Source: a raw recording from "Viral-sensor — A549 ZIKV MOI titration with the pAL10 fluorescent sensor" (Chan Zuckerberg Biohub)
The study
Live A549 human lung adenocarcinoma cells carrying a fluorescent Zika-virus sensor were filmed on a Dragonfly confocal, in one uninfected control well and in wells given Zika virus at MOI 0.2, 1 or 5 (16 fields per condition).

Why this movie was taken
It is one field of the MOI 5 well (well 04) in this titration, part of a viral-sensor timelapse collection; it was not chosen for what it shows. Left panel: confocal fluorescence, white = pAL10 (GFP readout). From general knowledge, not the record, such sensors are anchored in the endoplasmic reticulum and are designed to move to the nucleus when cut by the viral protease. Right panel: label-free phase of the same field, one plane. 0.412 µm per pixel; 100 frames, 30 min apart, 0 to 49.5 h after the first frame; time since infection is not recorded. Fluorescence is a projection that may not span the full cell depth, reduced in size, with fixed contrast and gamma 0.7; the brightest parts can saturate. Bleaching, drift and focus are uncorrected. Fields of one well may overlap, so they are not independent replicates.

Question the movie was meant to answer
Do the distribution and brightness of the sensor, and the shape and number of the cells, change over time at this virus dose, and if so when and in which cells?

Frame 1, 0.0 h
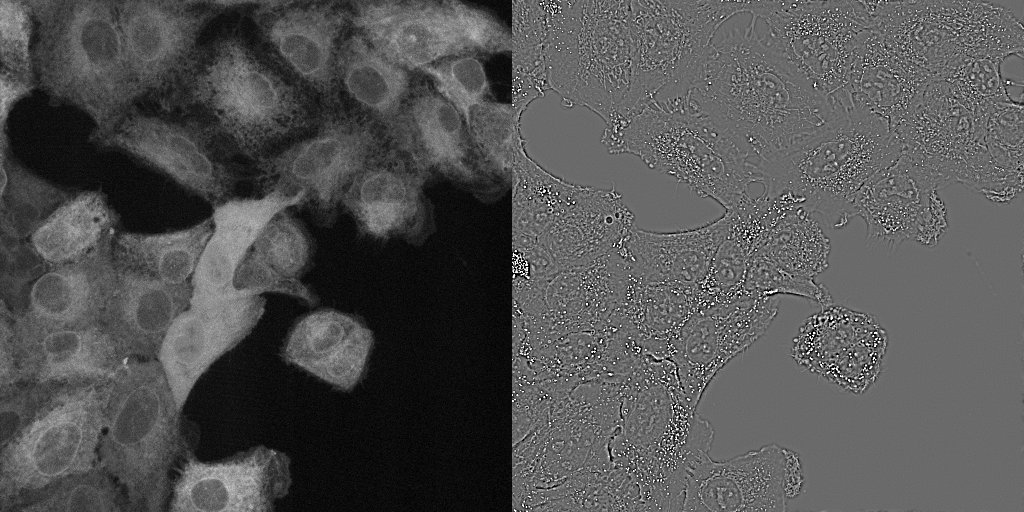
These A549 lung epithelial cells carry pAL10, a sensor that is probably tethered to the endoplasmic reticulum (ER) and reports viral protease activity. In other work, Zika virus translates its genome as one polyprotein on ER membranes, where the NS2B-NS3 protease cuts it and replication compartments form. If this sensor works as such reporters are designed to, the protease should also cut its tether, letting the GFP part enter the nucleus. The experiment asks whether and when that shift occurs at MOI 5, and whether cell damage follows.

At this moment most cells appear to hold the sensor intact: pAL10 fills a lacy cytoplasmic network and outlines nuclei as thin rims, as expected because the nuclear envelope is continuous with the ER, while nuclear interiors stay dimmer. Two adjoining cells at the edge of the gap differ, with bright, smooth signal and little contrast between nucleus and cytoplasm. They may be sisters expressing a lot of sensor or holding an untethered form; early cleavage is possible, but one frame cannot decide. The cells are mostly spread, with nucleoli and granules visible in phase, and the sheet leaves open substrate to spread into. I see no widespread rounding or lysis, so any infection has not yet caused obvious damage.

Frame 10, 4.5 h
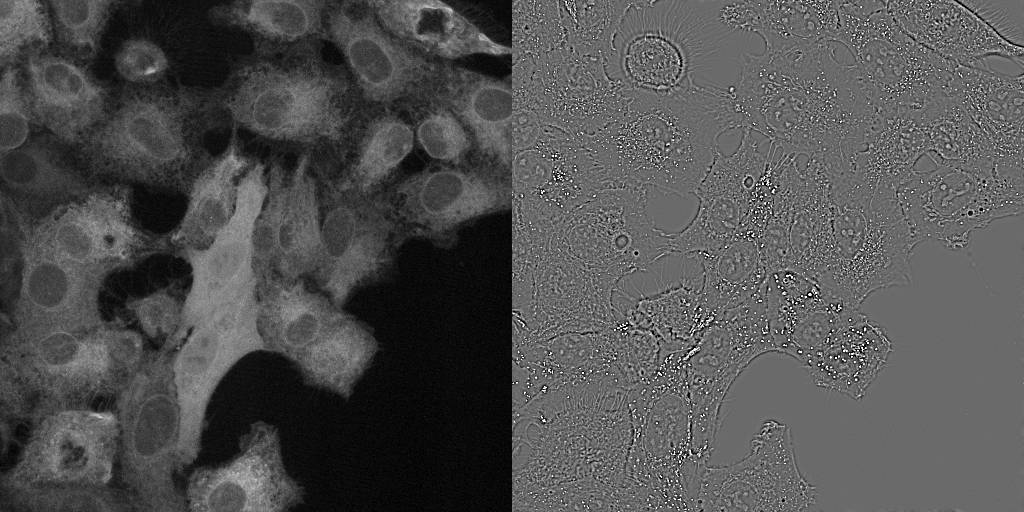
The sheet is still growing and migrating, with no convincing sign of new sensor cleavage. Several cells enter or complete mitosis. One near the left-hand gap splits into two rounded daughters at 2.0 h, and two small daughters, probably sisters, are spreading near the upper right by 4.5 h. Another cell has rounded up on retraction fibres. At least two more have lost their smooth nuclear rim around an irregular, pAL10-poor centre, as expected when the envelope breaks down and ER membrane is excluded from chromosomes and spindle. That pattern is mitotic, not a protease readout.

Protrusive cells narrow the left-hand gap, and the once isolated cell has joined the sheet. The bright pair stays smooth, with nuclei about as bright as cytoplasm throughout. This stability argues against cleavage just starting there and favours a pre-existing state, such as untethered sensor, though cleavage completed earlier remains possible. Elsewhere, interphase nuclei stay dimmer than the ER, so protease activity, if present, is below what this readout shows.

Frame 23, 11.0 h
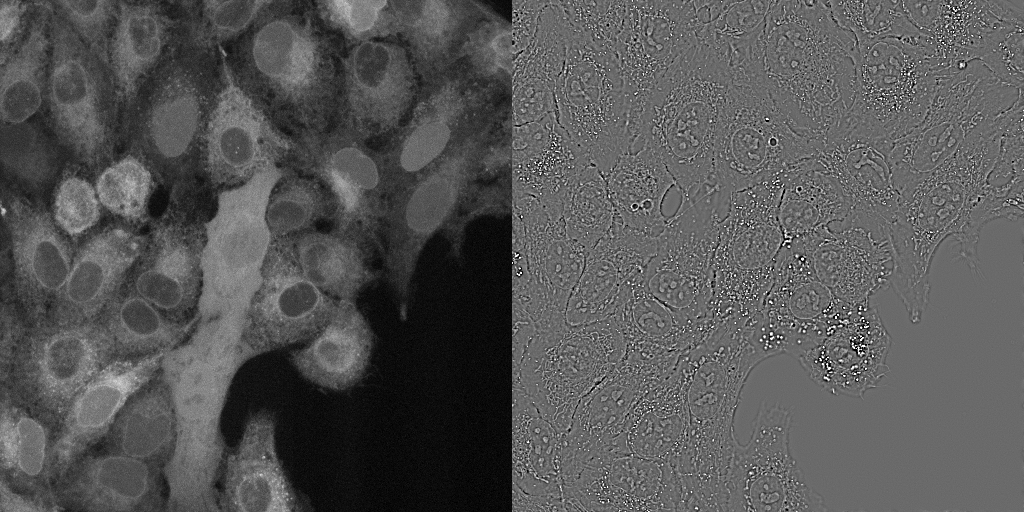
Sensor release has probably begun, cell by cell. In the spread cell left of and above the bright pair, nuclear GFP is about 0.7 of the ER signal at 8.0 h, 0.75 at 9.0 h and 0.9 at 10.0 h; it matches the ER at 10.5 h and passes it by 11.0 h while the cytoplasmic network fades. That cell does not divide meanwhile, so GFP moving from ER to nucleus, as expected after NS2B-NS3 cuts the tether, fits better than mitotic mixing. Two elongated cells by the large gap gain uniformly bright nuclei from about 9.0 h, and several others follow by 11.0 h.

Many neighbours, including the cell just above the bright pair, keep dim nuclei. Viral entry, replication or sensor level probably differs between cells. Uninfected cells from the same experiment keep rimmed, dim nuclei over these hours, which favours a viral cause; that the protease does the cutting is still inferred from the sensor's design.

Converted cells stay spread with visible nucleoli, so the shift precedes obvious damage. The sheet still closes small gaps, and a left-hand cell rounds at 10.0 h and is two daughters by 10.5 h. The bright pair remains largely unchanged.

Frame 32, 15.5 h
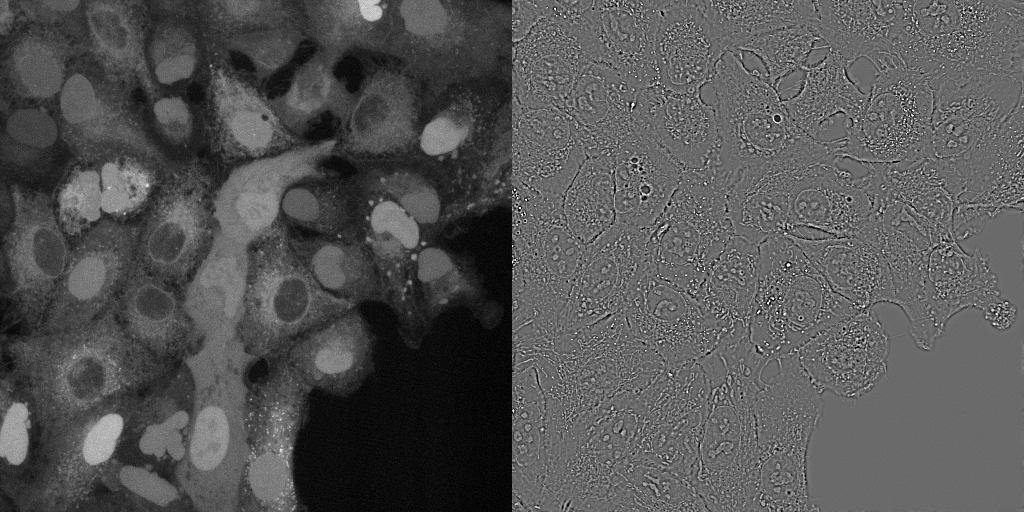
Sensor release is spreading through the sheet, probably because more infected cells have accumulated enough protease to cut pAL10. The rounded cell at the gap edge and the cell just above the dim-nucleus cell fill their nuclei over about 2-4 h, as gradual cleavage and nuclear import would produce. That dim-nucleus cell itself keeps a dark nucleus and lacy ER at 15.5 h, so timing still differs between neighbours.

Conversion does not stop division. The first cell to convert loses its nuclear outline at 14.0 h, rounds at 14.5 h and is two cells by 15.0 h, whose nuclei hold GFP again at 15.5 h. A converted cell by the large gap divides at the same time, and a third, near the upper centre, goes from a filled nucleus at 14.5 h to an irregular, GFP-poor centre at 15.0 h. This fits envelope breakdown and re-import of soluble GFP. The upper bright-pair cell rounds at 12.0 h and divides; the lower one now enriches GFP in its nucleus, so new cleavage is possible there.

Some converted nuclei become notched or lobed. In other work, Zika-infected cells gather ER and viral replication proteins into a large perinuclear compartment (PMC10754076); one may be pressing on these nuclei. Bright cytoplasmic puncta of unknown identity appear in some cells.

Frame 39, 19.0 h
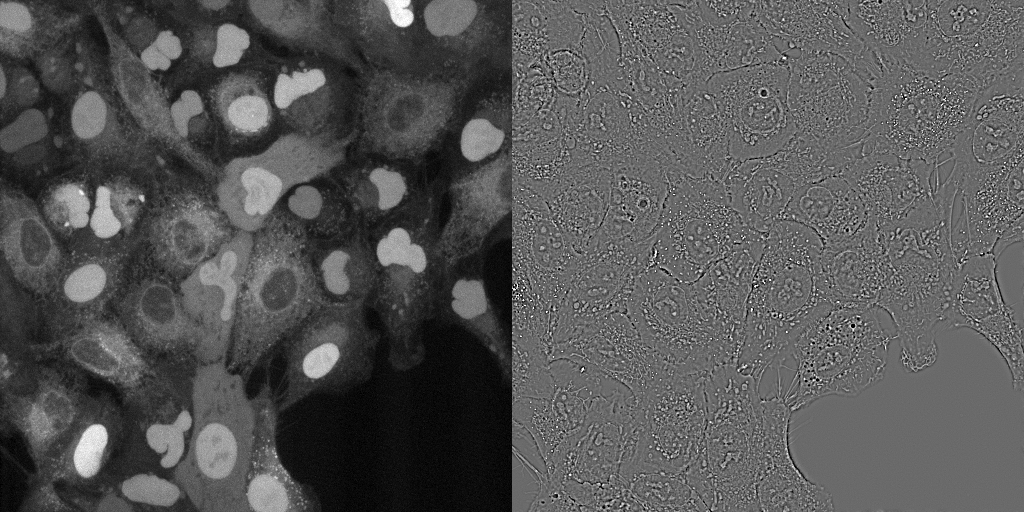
Converted cells complete mitosis, and nuclear deformation becomes the stronger change, some of it straight after division. In the upper-centre converted cell, two daughters are present at 15.5-16.0 h; one is first a ring around a dim centre, and its nucleus fills brightly by 16.5 h. This is re-import of sensor already released before mitosis, not new cleavage. That nucleus is then elongated and indented beside a rounded perinuclear mass, and the daughters of the first converted cell have two- or three-lobed nuclei by 16.0-17.0 h. Nuclei may therefore re-form around a bulky replication compartment, though cytoskeletal remodelling could also fold them. In the middle cell of the bright column, itself born at 12.0-12.5 h, a Y-shaped nucleus emerges. Other converted nuclei stay smoothly oval, so release does not require deformation.

The lower-left unconverted cell offers an internal comparison. It rounds with a dark centre at 17.0 h and is two daughters by 17.5 h, whose nuclei remain dim and rimmed through 19.0 h. Envelope breakdown alone therefore does not load GFP into nuclei, which supports cleavage in the converted cells.

By 19.0 h about three in four nuclei are GFP-rich; the rest keep ER-like signal. The gap-edge converted cell gains dark, round inclusions in phase, perhaps lipid droplets, but remains spread.

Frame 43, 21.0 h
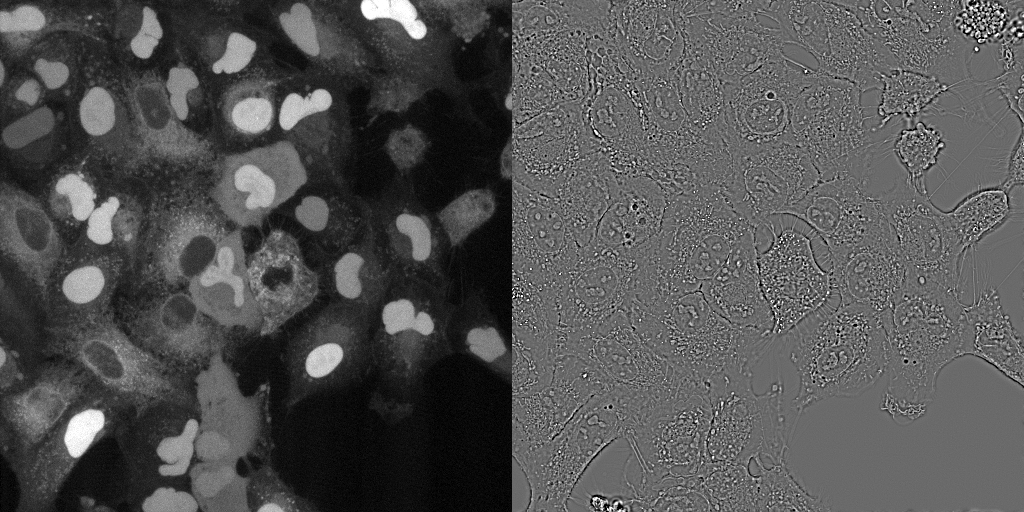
Unconverted cells enter mitosis almost together, while the first cells die at the field's margins. The ER-patterned cell at upper right is intact at 20.0 h, surrounds an irregular, pAL10-poor centre by 20.5 h, and is a compact body on retraction fibres at 21.0 h. Its right-hand neighbour also shows dark gaps and retracts, and the central dim-nucleus cell has the same dark centre and clumped ER at 21.0 h. ER excluded from the centre of a rounding cell fits envelope breakdown and a spindle better than death; none of these three blebs.

Death looks different. A cell at the lower edge breaks into a bubbling cluster by 19.5 h, and in the top right corner bubbles spread by 20.5 h as a large converted nucleus shrinks and then loses its GFP. Apoptosis fits both; the lower cell's sensor state is unclear.

Most converted cells stay spread. In some, a rounded mass of intermediate signal fits the nuclear indentation, supporting compression by a replication compartment. The lower bright-pair cell narrows at 20.0 h, becomes two blebbing bodies at 20.5 h and respreads as two daughters with GFP-rich nuclei at 21.0 h, so brief blebbing alone does not mean death.

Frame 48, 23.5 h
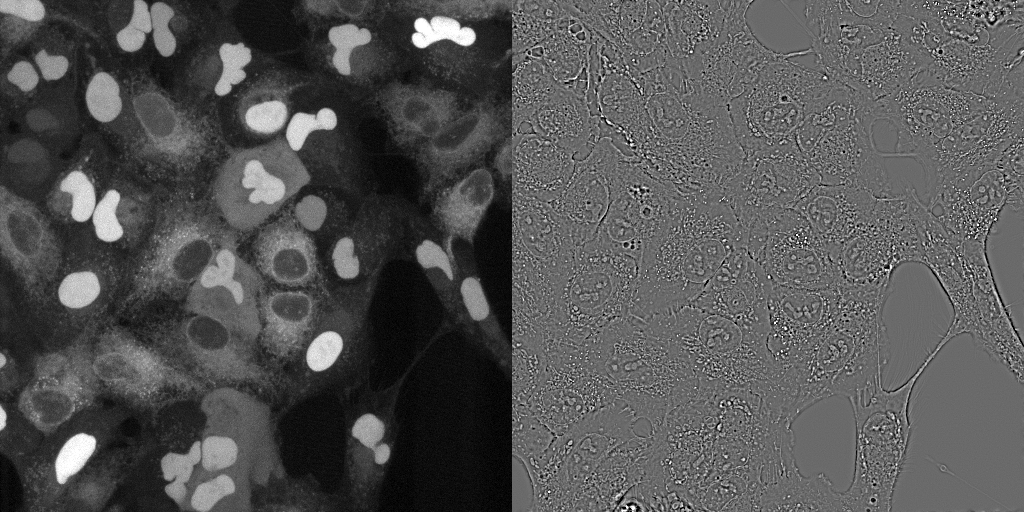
Division renews the sheet in cells with and without sensor release. At upper right, the compact body on retraction fibres gives two adjoining daughters with dim nuclei by 21.5 h, and the right-hand neighbour also spreads again. The central dark-centred cell becomes two rounded daughters at 21.5 h, and by 22.5-23.5 h both have smooth nuclear rims, dim nuclei and lacy ER. Rebuilding the envelope again leaves pAL10 tethered, so these lineages still lack detectable cleavage.

Converted cells behave differently. The daughters of the lower bright cell keep GFP-rich nuclei, as soluble GFP would give if re-imported after mitosis. At far upper left, a dim converted nucleus loses its GFP pattern by 22.0-22.5 h and two nuclei appear by 23.5 h, another apparent division. Two upper nuclei go from smooth or mildly indented to multilobed without dividing, so deformation also continues in interphase.

On the right, converted cells pull apart from 22.5 h, opening a hole; the bilobed-nucleus cell advances into the gap, left attached by a thin strand. Weakened adhesion or ordinary migration could explain this. The cells stay intact, without widespread lysis.

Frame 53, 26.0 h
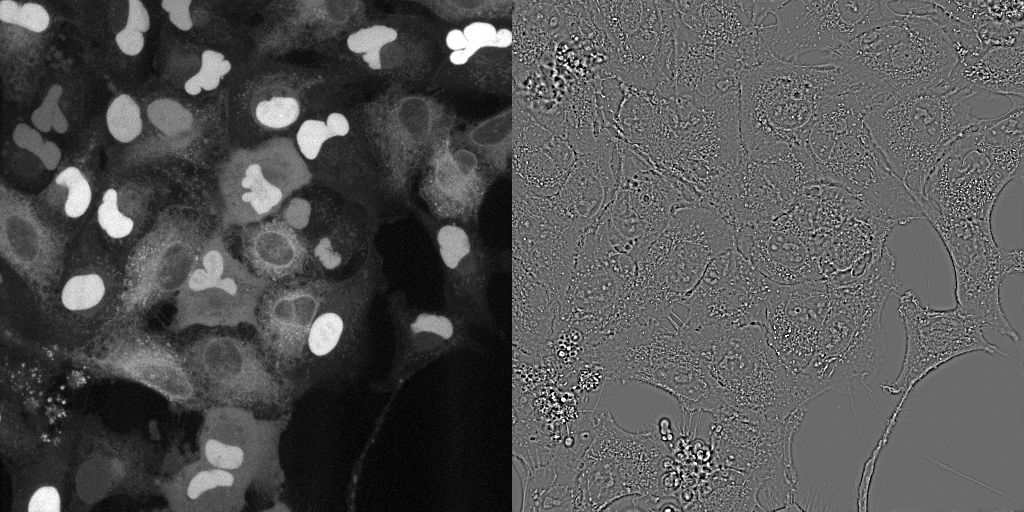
Cell death now reaches the interior of the sheet, and it strikes cells both with and without visible sensor release. The lower-left ER-patterned cell blebs by 24.5 h and is a cluster of fragments by 25.0 h, fitting apoptosis. Converted nuclei at upper left, and the trilobed one beside the lower bright cells, shrink into jagged pieces by 25.5 h as their cells bubble in phase, and lose their GFP by 26.0 h. Nuclear condensation followed by membrane failure, again apoptosis, fits best. Viral damage is likely, since sampled uninfected fields show no such clusters.

New release continues: the upper-left dim nucleus reaches about 0.85 of its ER signal at 23.5 h, matches it at 24.0-24.5 h and exceeds it 1.6-fold by 26.0 h. Central daughters and a right-hand cell fold or indent nuclei that remain dim and rimmed, so deformation does not require detectable release.

In one upper converted cell, GFP floods the cytoplasm at 24.0 h, then returns to a single lobed nucleus by 24.5 h. Without division, this suggests transient nuclear-envelope rupture and repair, perhaps caused by mechanical strain.

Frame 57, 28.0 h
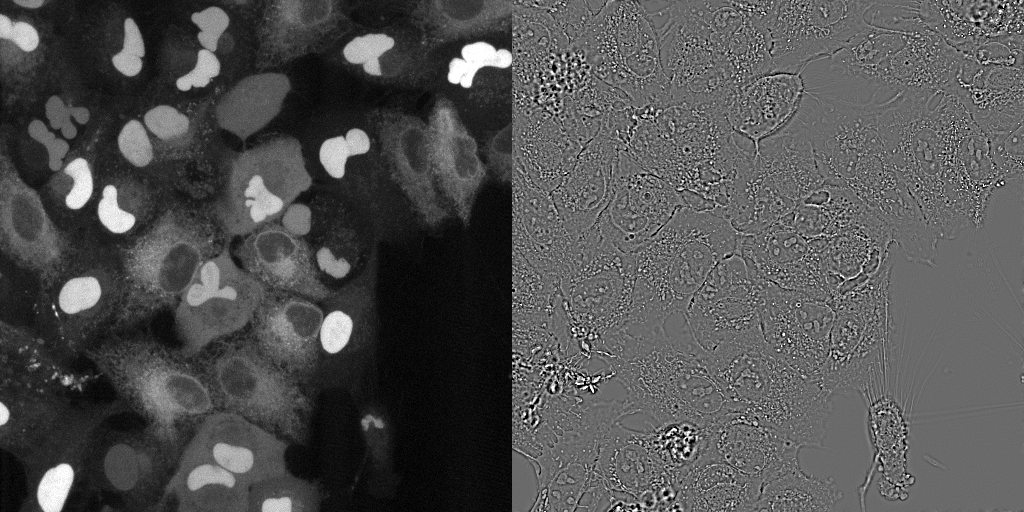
The sheet's free edge is giving way, probably because adhesion fails while cells still pull on each other. By 26.5 h a converted cell on the right edge has peeled off, trailing retraction fibres from the ER-patterned cells. It stays joined to the gap cell, then parts from it by 27.5 h near the field edge. The gap cell narrows at 27.0-27.5 h, and at 28.0 h is a shrunken, granular body with a small, broken-up nuclear signal, more like collapse than migration.

The upper-centre converted cell is probably entering mitosis. Its nucleus holds GFP through 26.5 h; by 27.0 h GFP fills the cell around a faint nuclear rim, and by 28.0 h the rim is gone and the cell is a smooth ovoid with even signal. Unlike the brief leak at 24.0 h, no nucleus remains visible and GFP has not returned, and unlike the dying cells this one does not bleb. Lasting envelope damage is the less likely alternative.

The lower central daughter loses its nuclear cleft while remaining unconverted, so such folds can reverse. pAL10-rich ER gathers beside both daughters' nuclei, perhaps reflecting replication-compartment growth.

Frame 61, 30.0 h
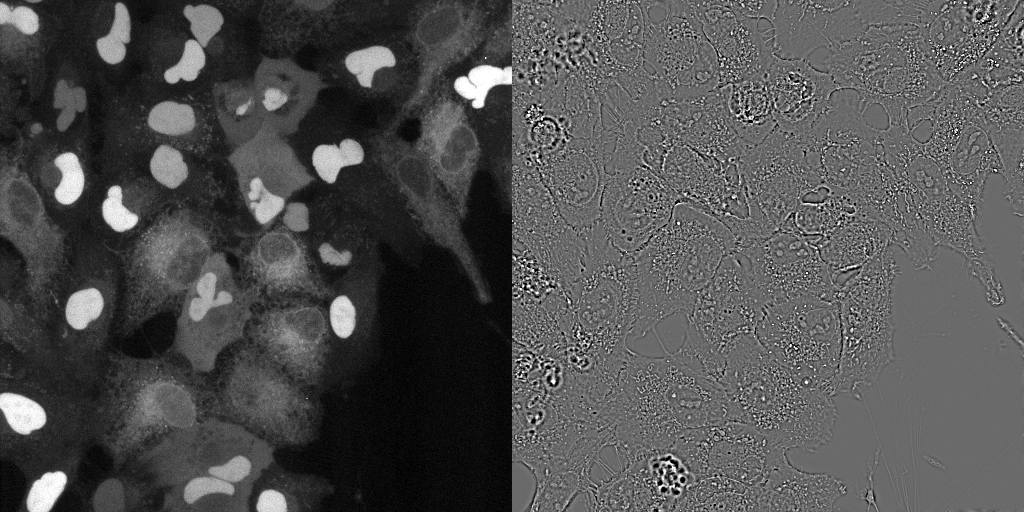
Cell division continues after sensor release. The upper-centre converted cell's ovoid body becomes two rounded cells by 28.5 h. They start spreading at 29.0 h, and GFP first appears in small nuclei at 29.0-29.5 h and then brightens, as soluble GFP would during re-import. Their nuclei are irregular and unequal at 30.0 h; re-formation may be incomplete, or segregation faulty.

One of the two multilobed converted nuclei at upper left is probably lost to death: its GFP fades at 29.5 h and is gone by 30.0 h beside a bubbling body. The shrunken gap cell regains a compact nuclear signal before leaving the field, so its death is unproven.

In the lower ER-patterned cells, nuclei approach the ER in brightness, perhaps from early cleavage, though overlying ER in the projection could mimic this. At the right edge, an unconverted cell extends a long process into the gap, so it remains motile.

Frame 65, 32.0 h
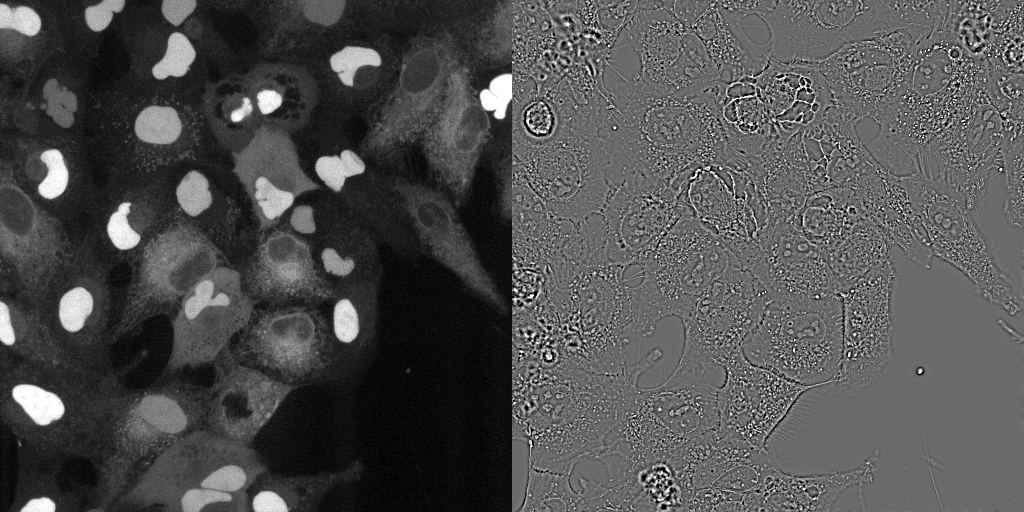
Sensor release continues, while swelling vacuoles become the clearest new sign of damage. The lower-left ER-patterned cell probably cuts its pAL10: its nucleus is still slightly dimmer than the ER at 30.0 h, exceeds it by 31.0 h as the rim disappears, and is about 1.7 times as bright by 32.0 h. This favours true cleavage over overlying ER. Its right-hand neighbour contracts abruptly between 31.5 and 32.0 h around a jagged, pAL10-poor centre, resembling earlier mitotic entries, though death cannot be excluded yet.

The two upper-centre daughters, already vacuolated in phase at 30.0 h, now have large, pAL10-free holes crowding their cytoplasm, yet they keep GFP in compact nuclei. Similar vacuoles surround a few other converted cells. In other work, Zika causes ER-derived vacuolation and paraptosis-like death (PMC6971992); that may be starting here, but these vacuoles' membranes are not identified.

Neighbouring central cells keep dim nuclei. The hole beside the Y-shaped nucleus widens, probably as cells retract, while the unconverted right-hand cell advances into the gap.

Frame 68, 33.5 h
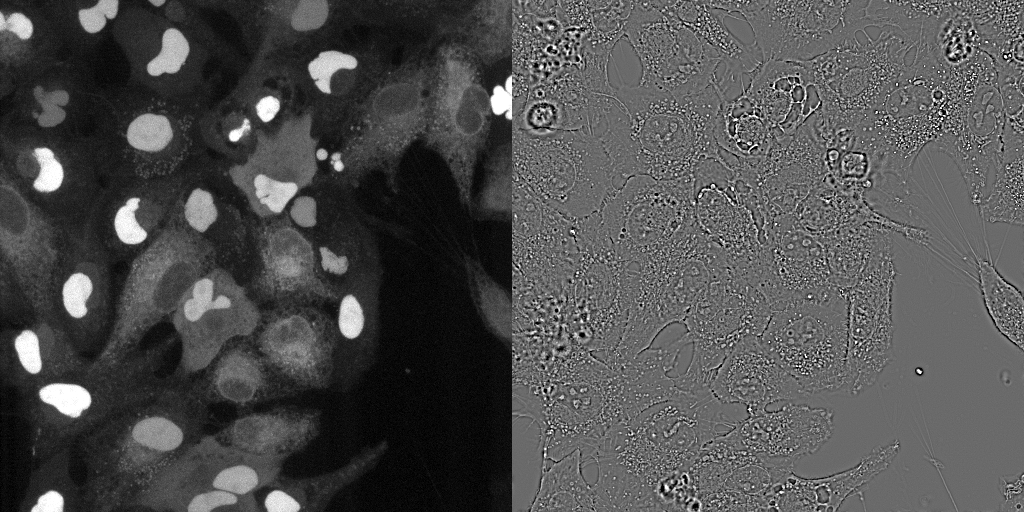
The sheet tears as one converted cell dies and its neighbour pulls away. The lobed-nucleus cell at upper right still holds nuclear GFP at 32.5 h, loses that pattern at 33.0 h as it contracts and roughens in phase, and leaves bright round bodies among blebs by 33.5 h, probably apoptotic fragments. The unconverted motile cell retracts toward the gap by 33.0 h, trailing long fibres, then re-elongates. Lost anchorage beside the dying cell may have released it, though the order is unresolved.

The dark-centred lower cell was mitotic: its two daughters appear by 32.5 h, and by 33.5 h the upper has a rimmed, dim nucleus, so pAL10 remains tethered.

In an upper converted cell, GFP floods the cytoplasm at 33.0 h and partly clears by 33.5 h while the nucleus persists, suggesting another transient envelope rupture. A left-hand oval nucleus becomes notched beside a rounded mass, supporting compression by a growing replication compartment. The vacuolated daughters keep nuclear GFP, but their cytoplasmic signal fades, perhaps through continued import.

